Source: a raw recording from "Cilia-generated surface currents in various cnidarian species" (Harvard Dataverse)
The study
Live cnidarians of many groups (corals, anemones, octocorals, jellyfish and others) were filmed with fluorescent beads to trace any water movement along the body surface, in support of a study of cilia-generated currents. There are usually three specimens or colonies per species, with no recorded treatments or controls.

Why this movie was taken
It is one recording of that survey, colony #1 of three of Isis hippuris, a gorgonian octocoral whose branches bear retractile eight-tentacled polyps. A concentrated suspension of 63-75 µm beads was applied; when is not recorded. Single view, magnified colour camera, red fluorescence lighting. Beads are bright dots or clumps, or discs when out of focus; glow enlarges them. Cilia are not labelled and no tissue stain is recorded, so tints depend on lighting. Orientation and µm/pixel are unknown. The 300 frames, 0.1668 s apart, cover 62.0-111.9 s of a 229 s video, taking 29.97 frames/s as real time; one frame in 5 was kept, the excerpt was chosen for a steady view, dark margins were cropped and contrast is unchanged. Beads can also move by sinking, leftover flow or animal movement, or stick in mucus; whole-view shifts and focus or brightness changes can come from the camera or operator.

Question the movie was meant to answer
Do beads on or near the colony surface move, and if so where, in what direction and how consistently?

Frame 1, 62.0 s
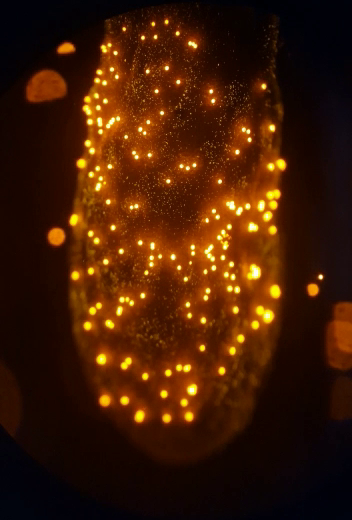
This is a blunt, rounded piece of an *Isis hippuris* colony, probably a branch tip. In this gorgonian, a jointed internal skeleton is wrapped in coenenchyme, a living tissue packed with calcareous sclerites and threaded by canals that connect the polyps. Each polyp can expand eight tentacles to feed or withdraw into this tissue. Cnidarian epidermis often bears cilia, and in some corals their coordinated beating drives water and mucus along the surface, helping to clear sediment and exchange gases. The beads test whether this colony's surface does the same: ciliary transport should carry neighbouring beads along consistent paths, whereas sinking or leftover flow should also move beads away from the tissue.

At this moment the polyps are probably withdrawn, since no tentacle crowns project from the smooth outline, although unstained tentacles could be hard to see. The coenenchyme carries well over a hundred beads, singly and in small clumps, including a denser patch partway along one flank; mucus, surface relief or uneven delivery could explain that patch. The much finer specks may be sclerites or other particles in or on the tissue. A few blurred beads lie beyond the branch at other depths. One frame cannot show whether any bead is being transported.

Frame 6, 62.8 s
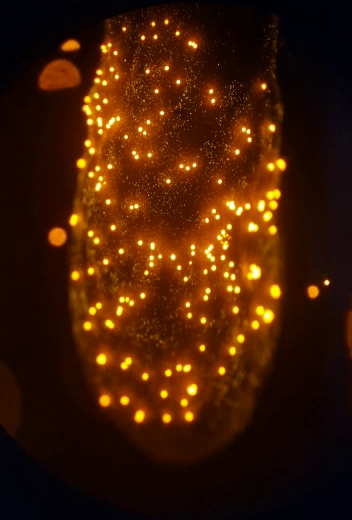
The colony is not visibly carrying beads along its surface over this 0.8 s. Beads across the flanks, the rounded end and the dense patch keep their positions relative to one another and to the fine specks in the coenenchyme. A shift of one bead width would be obvious, so any transport here is slower than that or absent. The beads may be held by mucus or simply resting on tissue whose cilia are too weak, inactive or sparse to move them; the frames cannot separate these. The outline is also steady, with no sign of polyps expanding or tissue contracting.

The surrounding water does move. Blurred beads on one side drift toward the branch while those on the other drift away, in broadly the same direction across the view. A sharper bead beside the branch also moves away, slanting toward the rounded end, but its blurred neighbour barely shifts. This uneven drift, at different depths, fits leftover bulk flow better than a current driven along the epidermis.

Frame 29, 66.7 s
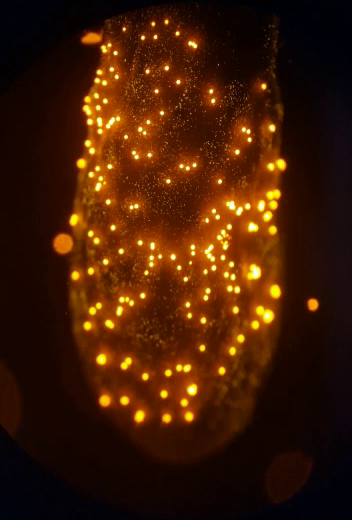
The colony still shows no ciliary transport of the beads on its surface, and nearly 4 s makes that a stronger test. The beads on the coenenchyme all hold their places. A shift of half a bead should have shown, so any carriage is probably slower than roughly 10 µm/s. In black corals, which are hexacorals rather than octocorals, epidermal cilia drive near-surface flow averaging about 270-340 µm/s (PMC13319206). Weak or inactive cilia would fit here, but beads trapped in mucus or simply settled could also stay put over beating cilia.

The water keeps moving, now clearly in several directions. One large blurred bead slides out of sight behind the branch's edge, where the movie cannot show whether it lands or passes on. Others creep past the flanks toward the rounded end, while one beyond that end moves the opposite way along the branch. Leftover swirling flow at different depths, with some sinking, probably explains this better than epidermal cilia. The branch neither contracts nor visibly extends polyps.

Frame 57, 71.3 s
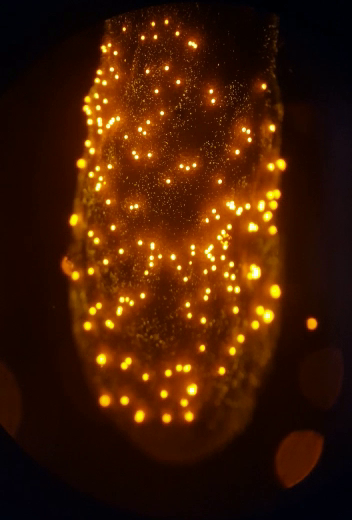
The colony still does not visibly carry beads along its coenenchyme. Beads on the flanks, the rounded end and the dense patch have kept their places for over 9 s, so any transport is probably slower than about 5 µm/s. Mucus or simple settling could hold them over beating cilia, so ciliary activity remains untested. The branch does not contract, and no tentacles are visible.

The water sorts into two opposed movements. One bead beside each flank creeps steadily toward the rounded end at similar speed. Beyond that end, two very blurred beads travel about five times faster the other way, one after the other along similar paths. This fits recirculating leftover flow at different depths, perhaps with sinking. A weak tipward ciliary current is possible, but another bead slips sideways behind the branch instead, where its fate is hidden.

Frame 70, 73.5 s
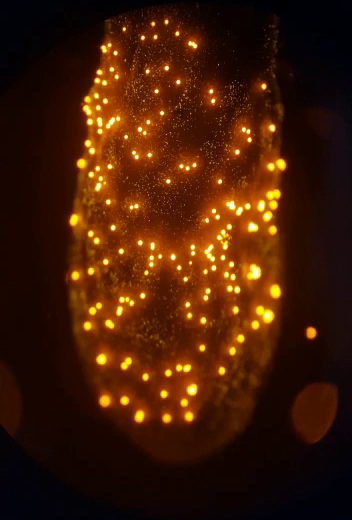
The colony still does not carry the beads lodged on its coenenchyme. Those on both flanks, around the rounded end and in the dense patch hold their spacing, and the outline stays steady, so neither surface transport nor contraction is evident. No tentacles are visible, so polyp feeding currents cannot be read from this view.

Water beyond the tissue keeps shearing. A fairly sharp bead off one flank advances steadily toward the rounded end by about its own imaged width, probably tens of µm/s or more. On the same side, a very blurred bead moves the opposite way, slanting outward, about five times faster and just as evenly. Because their blur places them at different depths, recirculating flow remains the best guess. Sinking or a weak ciliary current could still contribute to the slower movement, but the motionless surface beads give no support for cilia. At the other flank, a bead slips behind the branch edge while also edging tipward; whether it lands there is unseen.

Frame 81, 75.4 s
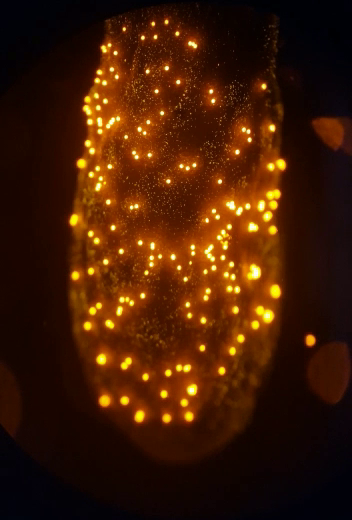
The colony is still not carrying its surface beads. Those on the coenenchyme have kept their spacing for over 13 s, so any transport of them is probably slower than about 3 µm/s. Adhesion to mucus or simple settling could hide beating cilia, so this limits bead clearance rather than ciliary activity itself. The branch does not contract, and no tentacles are visible.

Beside one flank, the fairly sharp bead keeps advancing steadily toward the rounded end and edges slightly closer to the tissue. A very blurred bead near it continues the opposite way and outward, roughly six times faster. Another blurred bead, farther back along the flank, brightens while drifting tipward and outward; it may be passing into better-lit water. Similar beads should sink in the same direction, so sinking alone cannot explain these opposed paths. Beyond the other flank, a blurred bead barely moves. Leftover recirculation at several depths remains likeliest, though a weak ciliary contribution is not excluded.

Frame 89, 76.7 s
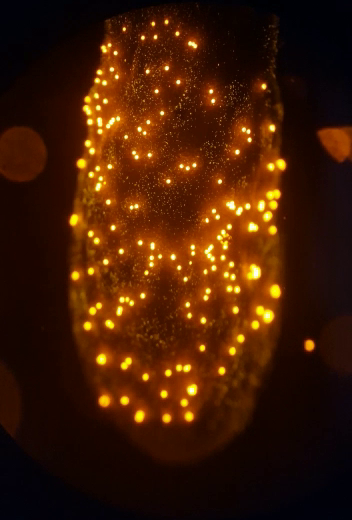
The colony still does not carry the beads resting on its coenenchyme; over nearly 15 s those on the flanks, the rounded end and the dense patch have kept their spacing. The outline shows no contraction and no tentacles are visible, so there is no sign that polyps drive the surrounding flow.

The water still moves in opposed directions. Blurred beads beside both flanks drift toward the rounded end at similar speeds, the one on the dense-patch side also slanting outward. The sharper bead on that side creeps tipward roughly half as fast and edges closer to the tissue, while its very blurred neighbour travels outward and the opposite way. Tipward drift on both sides would suit a ciliary current or sinking, but neither alone easily explains the reversed bead, so leftover recirculation at several depths remains likeliest.

One blurred bead becomes visible and another fades while moving little or steadily, probably crossing a lighting boundary rather than arriving or being captured.

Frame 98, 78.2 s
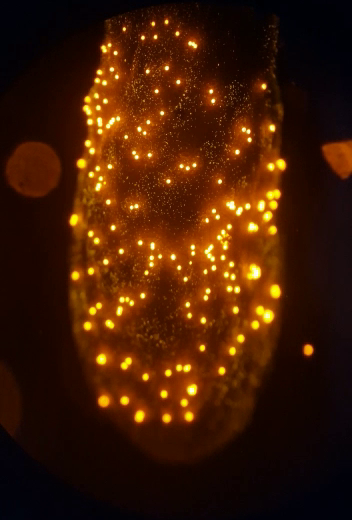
The colony still does not carry most beads resting on its coenenchyme, but one has begun to slip. More than 16 s in, those on the flanks and in the dense patch keep their spacing, while a slightly blurred bead beside the rounded end starts edging outward and tipward, so far by about a third of a true bead diameter. Its neighbours stay fixed, so this is a local loss of grip or a local push rather than clearance of that surface. The branch does not contract, and no tentacles are visible.

Water beside both flanks keeps moving steadily tipward. The two large blurred beads advance at nearly equal speed, but both also shift the same way across the view, toward the tissue on one side and away from it on the dense-patch side. This shared sideways drift suggests bulk flow, perhaps with sinking, more than a current drawn along each flank by cilia. The sharper bead creeps tipward about a third as fast, still edging slightly inward. Its very blurred, opposite-moving neighbour drifts outward and fades within about half a second, probably leaving the lit area, so that counterflow can no longer be followed there.

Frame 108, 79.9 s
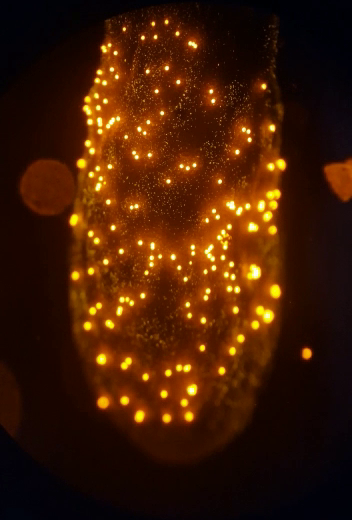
One bead beside the rounded end is now clearly slipping over the coenenchyme. It moves outward and tipward at about a quarter of a bead diameter per second, on the order of 15 µm/s, while its neighbours and nearly all beads on the flanks and in the dense patch stay put. Such isolated motion suggests mucus yielding, or the bead rolling or being pushed where it is poorly held; a ciliary current sweeping the whole tip should have moved its neighbours too. The branch does not contract and no polyps extend.

The surrounding water keeps moving tipward at a steady rate. The two very blurred beads beside the flanks advance at similar speeds, while the sharper bead creeps along at only about one-sixth of that, still edging inward. The fastest beads are therefore the most out of focus, probably well above or below the flank edges, where bulk flow or sinking is a better guess than epidermal cilia. The bead approaching one flank now overlaps or nearly meets its outline, but its blur means this is not evidence of contact or capture. Its partner now shows little sideways drift, so the shared sideways motion I noted earlier is weaker support for one uniform bulk flow.

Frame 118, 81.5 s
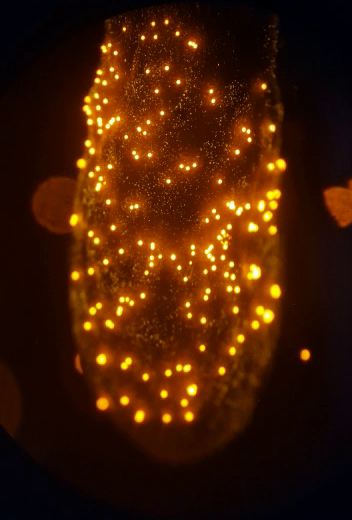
The bead slipping beside the rounded end goes on outward and tipward, slowing as it nears a total shift of about one bead diameter, while its neighbours stay put. Nearly all other beads on the coenenchyme, on the flanks and in the dense patch, keep their spacing, so the colony is not clearing its surface as a whole. The outline is steady, and no tentacles are visible.

The other clear events are behind the branch. The very blurred bead approaching one flank is now cut off by the tissue edge, so it is probably passing behind rather than meeting the near surface. Nearer the tip on that flank, another blurred bead emerges from behind the edge, heading mainly tipward. Beads that disappear there therefore need not have landed, although this one's origin is unknown.

Off the dense-patch side, the blurred bead continues tipward at similar speed, while the sharper bead advances only about one-twentieth as fast, still edging inward. Neighbouring water therefore moves at very different rates, as leftover flow sheared across depth would.

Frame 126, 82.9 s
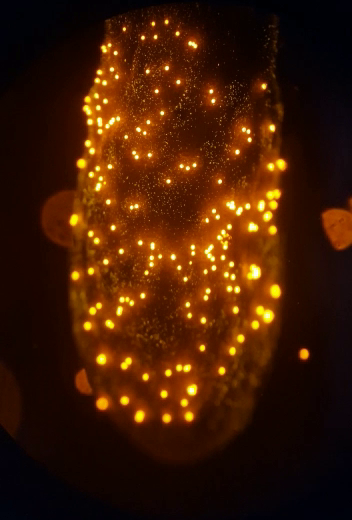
The bead that slipped beside the rounded end has almost come to rest, about one bead diameter from where it began, but two others now shift. Toward the base, one of two touching beads swings about its partner, tipward and outward. Near the flank opposite the dense patch, the end bead of a short chain starts to edge away from it. The sclerite-like specks around them stay fixed, so the tissue is not carrying these beads; they are probably rolling or slipping in mucus, though a weak local current is possible. Nearly all other beads keep their spacing, and no tentacles are visible.

Water outside the tissue continues tipward, but unevenly. The very blurred bead off the dense-patch side advances nearly twice as fast as the one sliding behind the opposite flank, which also moves inward. Near the tip, the bead emerging from behind that flank travels almost straight tipward while the branch narrows away from it.

The sharper bead has stopped advancing and just begun to edge baseward, well clear of the tissue. Steady sinking alone would not turn it, and landing on the visible surface cannot. It has probably met a change in the leftover flow, which needs no cilia.

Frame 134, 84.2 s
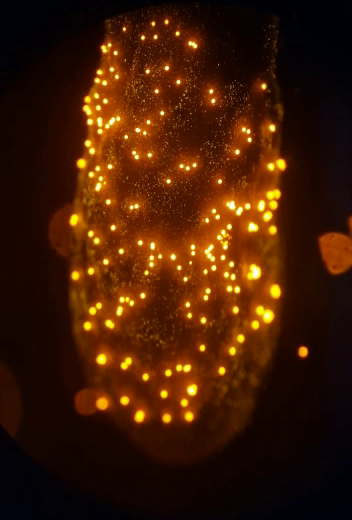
The colony still holds nearly all the beads on its coenenchyme, but one makes a quick local move. Toward the base, the bead swinging about its touching partner turns further outward and tipward within about a second, then stops. The specks beside it do not move, so it is probably rolling over its neighbour or being drawn by mucus rather than being carried by the tissue. The bead by the rounded end stays where its slip ended. Over more than 22 s the others on the flanks and in the dense patch keep their spacing, so sustained transport of those is probably below 1 µm/s. The branch does not contract, and no tentacles are visible.

In the water off the dense-patch side, the sharper bead now creeps steadily back toward the branch base by about a quarter of its imaged width, still edging inward. It is therefore suspended, and steady sinking alone cannot reverse it. Its path fits a slow turn in leftover flow, although a current driven by unseen cilia could also bend this way.

At other depths, the blurred beads beside both flanks continue tipward, faster on the dense-patch side. The bead near the tip has now almost fully cleared the tissue edge, so its passage behind the branch did not end in attachment.

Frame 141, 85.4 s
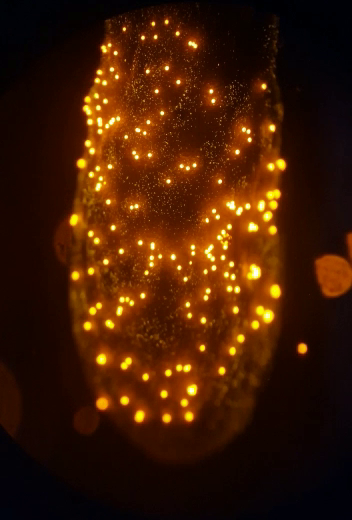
The colony still keeps nearly all its surface beads in place after more than 23 s. The bead that slipped by the rounded end and the one that swung about its partner are both at rest. Near the flank opposite the dense patch, the end bead of a short chain creeps a little farther outward. The outline does not contract, and no polyps visibly extend.

The water keeps its layered movement. The sharper bead continues slowly toward the branch base, still edging inward, which supports a true reversal. The very blurred bead on the same side travels tipward six to seven times faster, and another at the edge of view follows it, suggesting a sustained stream or shared sinking at that depth. On the opposite side, the bead near the tip has cleared the branch and travels almost straight on while the tissue curves away beneath it. A current hugging the epidermis would be expected to bend around the tip, so bulk flow or sinking fits better. That bead and the one behind the flank both fade, probably through uneven lighting rather than capture.

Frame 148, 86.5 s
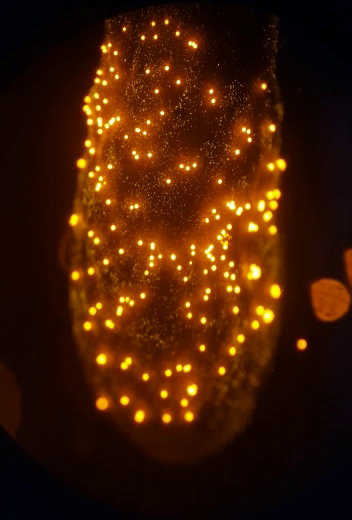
The colony still holds nearly all the beads on its coenenchyme. More than 24 s in, those that slipped or swung earlier are at rest, and only the end bead of a chain near the flank opposite the dense patch is still creeping outward, by far less than its own diameter. The outline is steady and no tentacles show, so neither broad surface clearance nor polyp activity is evident.

Off the dense-patch side, the sharper bead keeps creeping toward the branch base, now by over a third of its imaged width and perhaps slightly faster than just after it turned. The very blurred bead there goes the opposite way, tipward and slightly inward, about six times faster, with another following. These persistent opposed paths at different depths still suggest a slow eddy beside a faster stream, probably leftover flow; an unseen ciliary contribution remains possible.

Beyond the other flank, a large blurred bead barely moves while its neighbours go tipward. It may lie in a quiet layer or rest on something, so shared sinking does not explain every bead. The bead past the tip fades almost completely in open water, which supports uneven lighting rather than capture.

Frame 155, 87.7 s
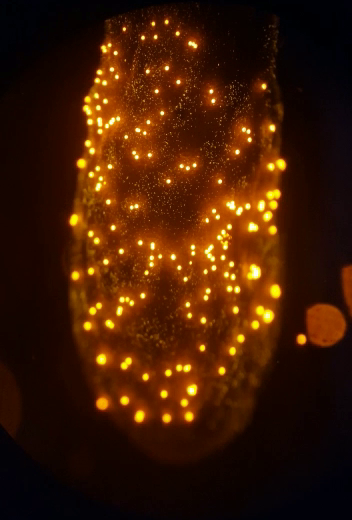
The colony shows no new bead movement on its coenenchyme. More than 25 s in, beads on the flanks, in the dense patch and around the rounded end hold their present spacing, including the few that had shifted earlier. The outline does not contract and no tentacles show, so settled or mucus-held beads remain uncleared, whether or not cilia beat beneath them.

Off the dense-patch side, the sharper bead creeps steadily toward the branch base by nearly half its imaged width, slightly faster than before, but its inward drift has almost ceased. It is therefore not being drawn onto the tissue, and its turn from tipward and inward to nearly straight baseward still suits a slow eddy. The very blurred bead moves tipward and slightly inward over five times faster until the two nearly overlap in view, yet neither visibly swerves. Their unlike blur suggests they are passing at different depths. Sheared leftover flow remains likeliest, with an unseen ciliary contribution still possible.

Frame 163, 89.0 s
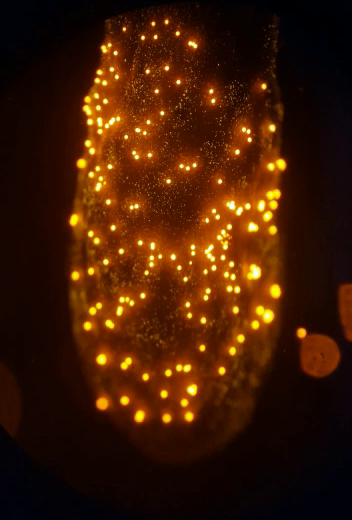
The colony again shows no bead movement on its coenenchyme. At 27 s, the few beads that had slipped or swung are still, and the many that never moved keep their spacing, so sustained transport of those is probably below 1 µm/s. The outline does not contract and no tentacles show. Mucus or simple settling could still hold beads over beating cilia.

Off the dense-patch side, the two opposed beads complete their pass. The sharper one creeps baseward by over half its imaged width, slightly faster again and with no inward drift, while the very blurred one slides tipward and slightly inward about five times faster. They neither stick nor deflect, which supports my guess that they lie at different depths in sheared water. The bead following the blurred one also goes tipward and inward, but at only about 60% of its speed, so that stream is itself uneven. Leftover flow with some sinking remains likeliest. Beyond the other flank, the large blurred bead stays nearly still.

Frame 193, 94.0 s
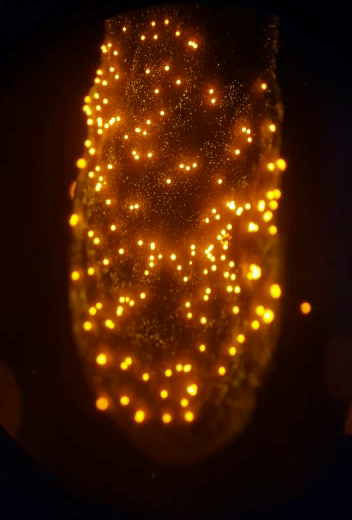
The colony still holds nearly all the beads on its coenenchyme after 32 s. The exception in this interval is the end bead of a chain near the flank opposite the dense patch, which creeps farther outward and slightly baseward, opening a gap behind it. It moves toward another clump, so bead-to-bead attraction through mucus, rolling or a weak local current could each be responsible. The branch does not contract, and no tentacles show.

Off the dense-patch side, the sharper bead climbs more than two of its imaged widths toward the branch base at nearly constant speed, so it has stopped accelerating, and it now veers progressively away from the tissue. A much finer speck off the same flank, more than a branch width nearer the base, also drifts baseward and outward. The reversal therefore spans much of that flank, which fits leftover water changing direction better than one small eddy. A current drawing beads onto the epidermis does not fit. The two very blurred beads continue tipward and inward at unequal speeds and fade in open water, probably as they leave the light. At the opposite flank, another blurred bead seems to emerge from behind the edge, heading tipward. Hidden ciliary pumping is not excluded.

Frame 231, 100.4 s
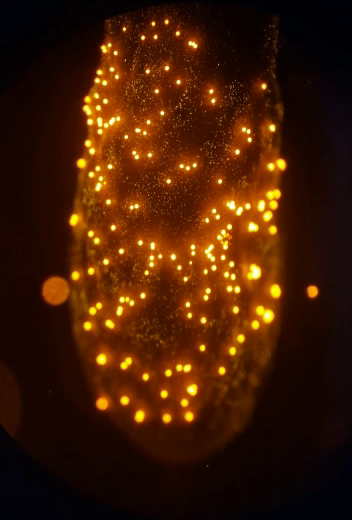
The colony still keeps nearly all its surface beads in place at 38 s, so sustained transport of those is probably below 1 µm/s. Near the flank opposite the dense patch, the bead leaving its chain creeps a little farther outward, to about half a bead diameter in all, and then pauses. The branch does not contract and no tentacles show.

At that flank, the emerging blurred bead clears the tissue edge and travels tipward and outward on a nearly straight path, speeding up slightly, while the surface beads it passes stay put. It therefore lies behind the branch, and a current hugging the epidermis is a poor fit for its departure; bulk flow plus sinking is likelier.

Off the dense-patch side, the sharper bead's baseward climb dies away almost completely while its outward drift continues and it grows slightly more blurred, so it is also changing depth. The finer speck nearer the base on that side slows in the same way at nearly the same time, so the water along much of the flank is easing together. Another fine speck crosses beyond the rounded end toward that side, gradually accelerating. Being mainly sideways, its motion is not simple sinking and supports circulating water, though a hidden ciliary contribution remains possible.

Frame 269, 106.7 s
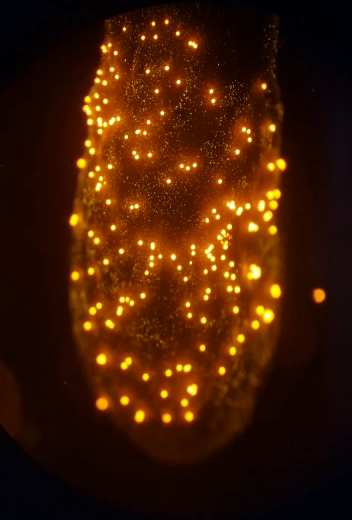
Several beads near the base and the flank opposite the dense patch now shift on the coenenchyme, while nearly all others stay put. The bead that swung about its touching partner swings again, tipward, then stops. A single bead nearer the flank jumps tipward by about a sixth of a bead diameter at almost the same moment. Soon after, the bead leaving its chain moves on outward and baseward toward a neighbouring clump. Surrounding specks stay fixed, so the tissue does not move them. The start-and-stop motion and unlike directions fit local slipping, rolling or sticking in mucus better than a steady ciliary conveyor. The branch does not contract and no tentacles show.

Off the dense-patch side, the sharper bead pauses in its baseward climb, drifts outward and turns tipward again, its heading now rotated almost full circle. The finer speck nearer the base turns tipward too, so the flow along that flank is probably unsteady as a whole. A very blurred bead sweeps inward and tipward over ten times faster, probably at another depth.

Beside the opposite flank, the departing bead continues tipward and outward, then fades in open water. Nearby, a fine speck makes a U-turn, from tipward and inward to baseward along the tissue. Leftover flow remains likeliest; hidden ciliary pumping is possible.

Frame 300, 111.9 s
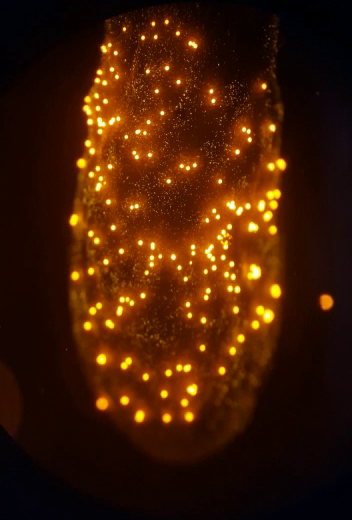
The last clear surface event is a bead joining a clump. Near the flank opposite the dense patch, the bead that left its chain moves on outward until it touches the neighbouring clump and stops, about one bead diameter from where it started. Throughout this 50 s excerpt only a few beads slipped or swung like this, each by roughly a bead diameter or less and not in one shared direction along the branch. Nearly all others keep their spacing, so sustained transport of them is probably below 1 µm/s. The branch does not contract and no tentacles show. This rules out broad visible clearance, not ciliary beating, because mucus or settling could still hold the beads.

Off the dense-patch side, the sharper bead carries on outward and tipward by about two-thirds of its imaged width, gathering speed slightly. It also looks a little larger and duller, so it is probably changing depth, and its turning path is better read as a three-dimensional drift than a flat, closed eddy. The very blurred bead slides inward and tipward about ten times faster and fades within 2 s.

Beside the opposite flank, the fine speck runs baseward over three times as fast as the sharper bead and still accelerates, with almost no inward drift. Leftover unsteady flow remains the best explanation, though hidden ciliary pumping is not excluded.

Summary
The *Isis hippuris* coenenchyme, a sclerite-packed tissue linking the polyps, could in principle clear particles with ciliated epidermis and mucus. Here it mostly retained its beads. From 62.0 to 111.9 s nearly all beads on the flanks, in the dense patch and around the rounded end kept their spacing, so sustained transport of them was probably below 1 µm/s. A few beads did shift, each by about one bead diameter or less: one by the rounded end slipped outward and tipward (76.7-82 s), one toward the base swung about its touching partner (mainly 81-84 and 100-103 s), and one left a chain near the flank opposite the dense patch (from 81 s) and joined a neighbouring clump by about 110 s. The specks around the last two stayed fixed. The branch did not contract and no tentacles showed; the polyps were probably withdrawn.

Water beyond the tissue moved throughout, in opposed directions at different depths. Blurred beads mostly travelled tipward (76.7-89.0 s), although some earlier ones went the other way. A sharper bead crept tipward, turned baseward by 84.2 s, veered outward by 94.0 s and turned tipward again by 106.7 s. A fine speck farther toward the base reversed at nearly the same times. Unsteady, sheared leftover flow, with some sinking, is likeliest.

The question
Partly answered. Nearly all surface beads did not move, as comparing 62.0, 87.7 and 111.9 s shows. The few that did moved briefly, started and stopped at different times, and were not joined by most neighbours. All drifted somewhat toward the flank opposite the dense patch, but some went tipward and one baseward. The two other colonies filmed likewise show mostly fixed beads with a few short local shifts. Nearby suspended beads moved without one consistent direction: tipward beside both flanks at 76.7-82.9 s, opposed at 73.5 s, and the sharper bead reversing at 84.2-94.0 s. The movie therefore gives clear evidence against broad, sustained clearance of these lodged beads, but does not settle whether cilia beat or pump water. Mucus could hold the beads, and leftover flow was not controlled for.

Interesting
1. A few beads slipped, swung about a partner or crossed to another clump while nearly all neighbours stayed put (76.7-111.9 s). Mucus may have yielded or drawn beads together, beads may have rolled down the curved surface, or small patches of epidermis may have pushed them. The movements are certain, their cause is not. High-speed imaging of cilia with labelled mucus, compared with cilia-arrested tissue, would help.

2. Beads are patchily retained, dense along part of one flank and sparse in some speck-rich areas. Mucus, withdrawn-polyp openings or surface relief could govern where they lodge; uneven delivery is equally possible. The pattern is clear, any biological cause a guess. Rinsing and reapplying beads evenly, then mapping polyps, sclerites and mucus, would show whether it recurs.

3. The sharper bead's heading turned almost full circle, and a speck more than a branch width away reversed nearly in step (about 82-107 s). That favours unsteady water along the whole flank over a small local eddy; hidden ciliary pumping is a weak possibility. Longer recordings after the water settles, with smaller neutrally buoyant tracers and a cleaned skeleton of matching shape, could separate them.

